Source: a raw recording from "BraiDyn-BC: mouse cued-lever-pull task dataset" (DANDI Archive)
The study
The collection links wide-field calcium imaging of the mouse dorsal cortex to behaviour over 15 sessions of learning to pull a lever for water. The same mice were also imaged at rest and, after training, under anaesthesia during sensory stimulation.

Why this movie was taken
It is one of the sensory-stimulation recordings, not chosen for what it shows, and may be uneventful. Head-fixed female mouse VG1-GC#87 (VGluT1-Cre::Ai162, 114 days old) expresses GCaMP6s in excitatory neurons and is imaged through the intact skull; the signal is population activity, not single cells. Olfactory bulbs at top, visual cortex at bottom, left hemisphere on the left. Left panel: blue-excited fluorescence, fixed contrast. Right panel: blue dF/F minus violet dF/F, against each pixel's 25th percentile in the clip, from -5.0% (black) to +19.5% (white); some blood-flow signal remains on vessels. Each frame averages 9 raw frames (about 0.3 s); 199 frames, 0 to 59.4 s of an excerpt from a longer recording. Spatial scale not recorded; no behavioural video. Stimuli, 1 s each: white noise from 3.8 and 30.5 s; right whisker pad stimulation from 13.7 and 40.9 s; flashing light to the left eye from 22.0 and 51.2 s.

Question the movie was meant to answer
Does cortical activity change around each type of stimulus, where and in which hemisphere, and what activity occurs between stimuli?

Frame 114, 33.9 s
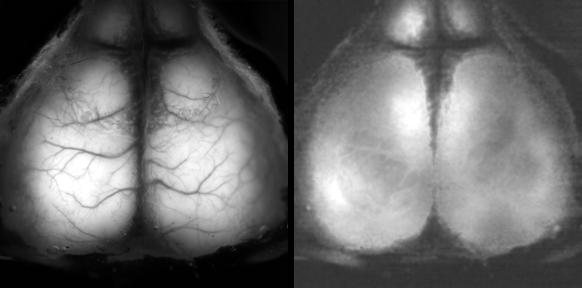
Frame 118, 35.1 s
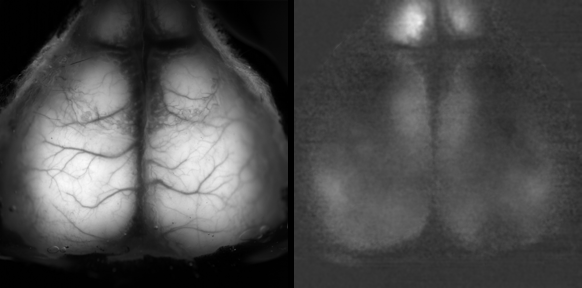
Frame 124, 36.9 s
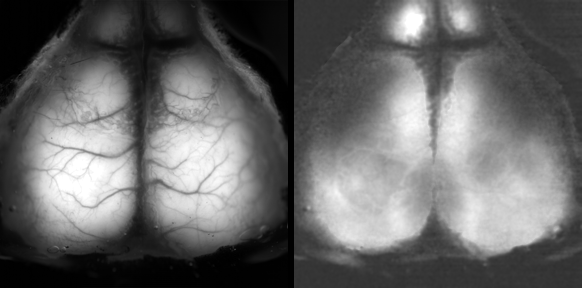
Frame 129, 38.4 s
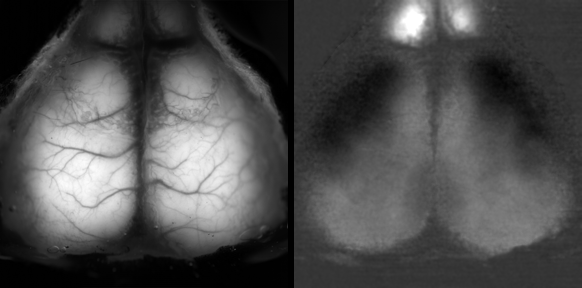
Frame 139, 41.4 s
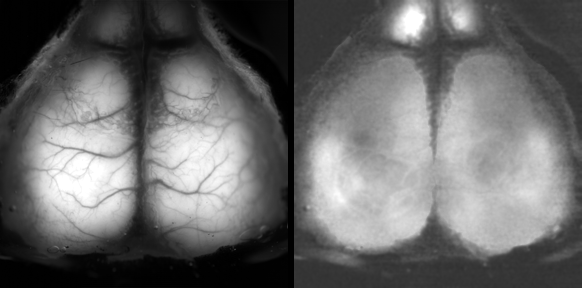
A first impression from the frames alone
A roughly 16 s olfactory bulb calcium episode that continues through cortical silences. Seen: the bulbs brighten from about 31 s, stay high through cortical waves and near-silences (35.4, 39.0, 44.1 s), and dim by 47.4 to 47.7 s while cortex keeps cycling. The notes record a rise in uncorrected fluorescence too, which added blood should oppose. Inference: bulbar excitatory neurons moved to a sustained active state on a much slower time scale than cortical waves, perhaps through airflow, an odour in the anaesthetic line or a change in arousal. The left bulb strengthened during the 36.9 s wave, so independence is partial. The background mentions no olfactory stimulus.

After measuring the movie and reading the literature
Smell centres stay active through cortical pauses under anaesthesia
In one anaesthetised mouse given no smell on purpose, both olfactory bulbs became more active for about 13 seconds while the cortex kept cycling every few seconds, and two other mice showed smaller, shorter rises, on one side only in one of them.

What could not be tested comes first: breathing, nostril airflow, room odour and anaesthetic depth were not recorded, raw violet images were not supplied, and only one minute of a 15 minute recording was available. The cause is therefore open.

What is seen is firm. The olfactory bulbs are the first brain station for smell. Both brightened from about 31 s, peaked at 37.5 s and fell by 48 to 52 s, with a half-height width of about 13 s and a peak near 14 baseline standard deviations. The cortex kept cycling, and in its silence at 44 s the bulbs were still high. Uncorrected fluorescence rose 22% and 19%, so the left bulb's apparent dominance is partly a display effect.

It is probably neuronal. Estimated violet change is -1.3% on the left and a rougher -4.4% on the right; the image did not shift, though sharpness measures disagree. The 0.3 s averaging cannot create a 13 s rise. The 25th-percentile baseline sets zero within each clip but not the time course.

Rises occurred in 3 of 3 anaesthetised mice, 4 episodes in all. Those in the other two mice were smaller (6 to 9%) and shorter, 5 to 10 s at half height. Two of the four, both in rec_16130675, were in the left bulb alone. In 6 of 6 anaesthetised bulbs 73 to 92% of variance was slow, against 15 to 17% in cortex. This is not special to anaesthesia: one of three awake movies, from this same mouse, was equally slow.

Separation from cortex is partial. Cortex explains about a third of the faster bulb variance in the main mouse, and medial frontal cortex was more active during the episode. Pooled over 18 stimuli, the bulbs rose slightly afterwards (p = 0.0015). Without the white noise at 30.5 s, and after removing cortex-linked signal, no clear effect remained (p = 0.16). The main rise began 0.6 s after that noise, so a trigger is possible for this one event.

Airflow or odour reaching one nostril would explain the one-sided episodes; shared breathing or arousal would explain the two-sided ones. Both are inferences, and I give the first about 45%.

The source paper describes bulb traces only in an awake session. The nearest paper opened, PMC3166066, reports minute-scale oscillations in a few rat bulb units that mostly survived partial nerve block. Left as new are seconds-long, bulb-wide rises viewed beside cortical waves, one-sided in one mouse. The full recordings of all 25 mice, with violet traces, would show how common this is; nostril airflow recording or occlusion would test the driver.

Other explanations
1. Arousal, anaesthetic depth or neuromodulation, about 30%. For: two-sided in 2 of 3 mice; medial frontal cortex mean 3.3 before, 6.7 during, 3.9 after, circular-shift p about 0.02 uncorrected, one event. Against: 2 one-sided episodes in 1 mouse.
2. Intrinsic bulb rhythm, about 15%. For: PMC3166066, PMC7244196. Against: minutes in one, accessory bulb in the other.
3. Stimulus-driven, about 10%. For: the main rise starts about 0.6 s after white noise. Pooled over 18 stimuli in 3 mice, bulbs rose by 0.25 SD (24 of 36 bulb-stimulus pairs, p = 0.0015); without the 30.5 s noise 0.21 SD, p = 0.009. Against: after removing cortex-linked signal 0.11 SD, p = 0.046, and without the 30.5 s noise 0.07 SD, p = 0.16; cortex itself responds (0.72 SD, p = 0.003). Noise alone, without 30.5 s: p = 0.46. So stimuli may nudge the bulbs, directly, by arousal or by scattered cortical light, and triggering of the main episode is not excluded.
4. Blood flow, focus or other artefact, about 10%. Against: blue rise, small estimated violet change, no in-plane shift in the main movie (up to 0.24 px in rec_16130813, correlation with bulbs about -0.1). Open: raw violet and axial focus; sharpness correlates with bulb signal at -0.4 to -0.8 in 5 of 6 bulbs' traces except rec_16130675 right (0.19), which a brightness change can also produce.
5. Odour in the anaesthetic line: excluded, as anaesthesia was injected.

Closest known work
Nearest: PMC3166066 (passages opened): anaesthetised rat main bulb; a few units oscillated with a period of several minutes, usually unchanged by partial olfactory nerve block. Same: slow spontaneous main-bulb activity. Differs: single units, minutes, no cortex or bilateral view.
PMC7244196 (passages opened): infra-slow bursts of accessory-bulb mitral cells, about 6-9 s in slice recordings. Differs: accessory bulb, glomerulus-specific.
PMC3778317 (passages opened): basal forebrain stimulation raised mitral/tufted firing for 2-35 s in urethane mice. Differs: electrically evoked.
PMC7378796 (passages opened): bulb neurons under the same anaesthetic mixture; sniff-locked activity. Differs: sniff time scale.
PMC3610170 (passages opened): mitral/tufted imaging, global fluctuations linked to sniffing. Differs: mainly odour responses.
PMC3027679, PMC3398873 (abstracts only): airflow changes bulb odour responses in anaesthetised rats.
PMC12307678 (passages opened): source paper; bulb traces described only in an awake session.
Left as new: seconds-long, bulb-wide rises seen with both bulbs and dorsal cortex together, one-sided in 1 of 3 mice.

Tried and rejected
Display damping as the cause: rejected, blue alone rises more. In-plane motion: none in the main movie. Breathing proxy from fast fluctuations: left SD 0.35 before and during, right 0.27 to 0.35; inconclusive, since 0.3 s averaging removes most breathing. Stimulus triggering: not fully rejected. Full independence from cortex: rejected in the main mouse (r about 0.25, circular-shift p < 0.01) and rec_16130813 left bulb (r 0.23, p 0.01); not detected in rec_16130675. My earlier statement that awake bulbs vary faster holds in only 2 of 3 awake movies, and my 10-20 s range was too long at half height. First boxes in rec_16130675 caught only the bulb's front edge and were replaced. A right-lags-left correlation of 0.60 at 7 s there rests on too few cycles.

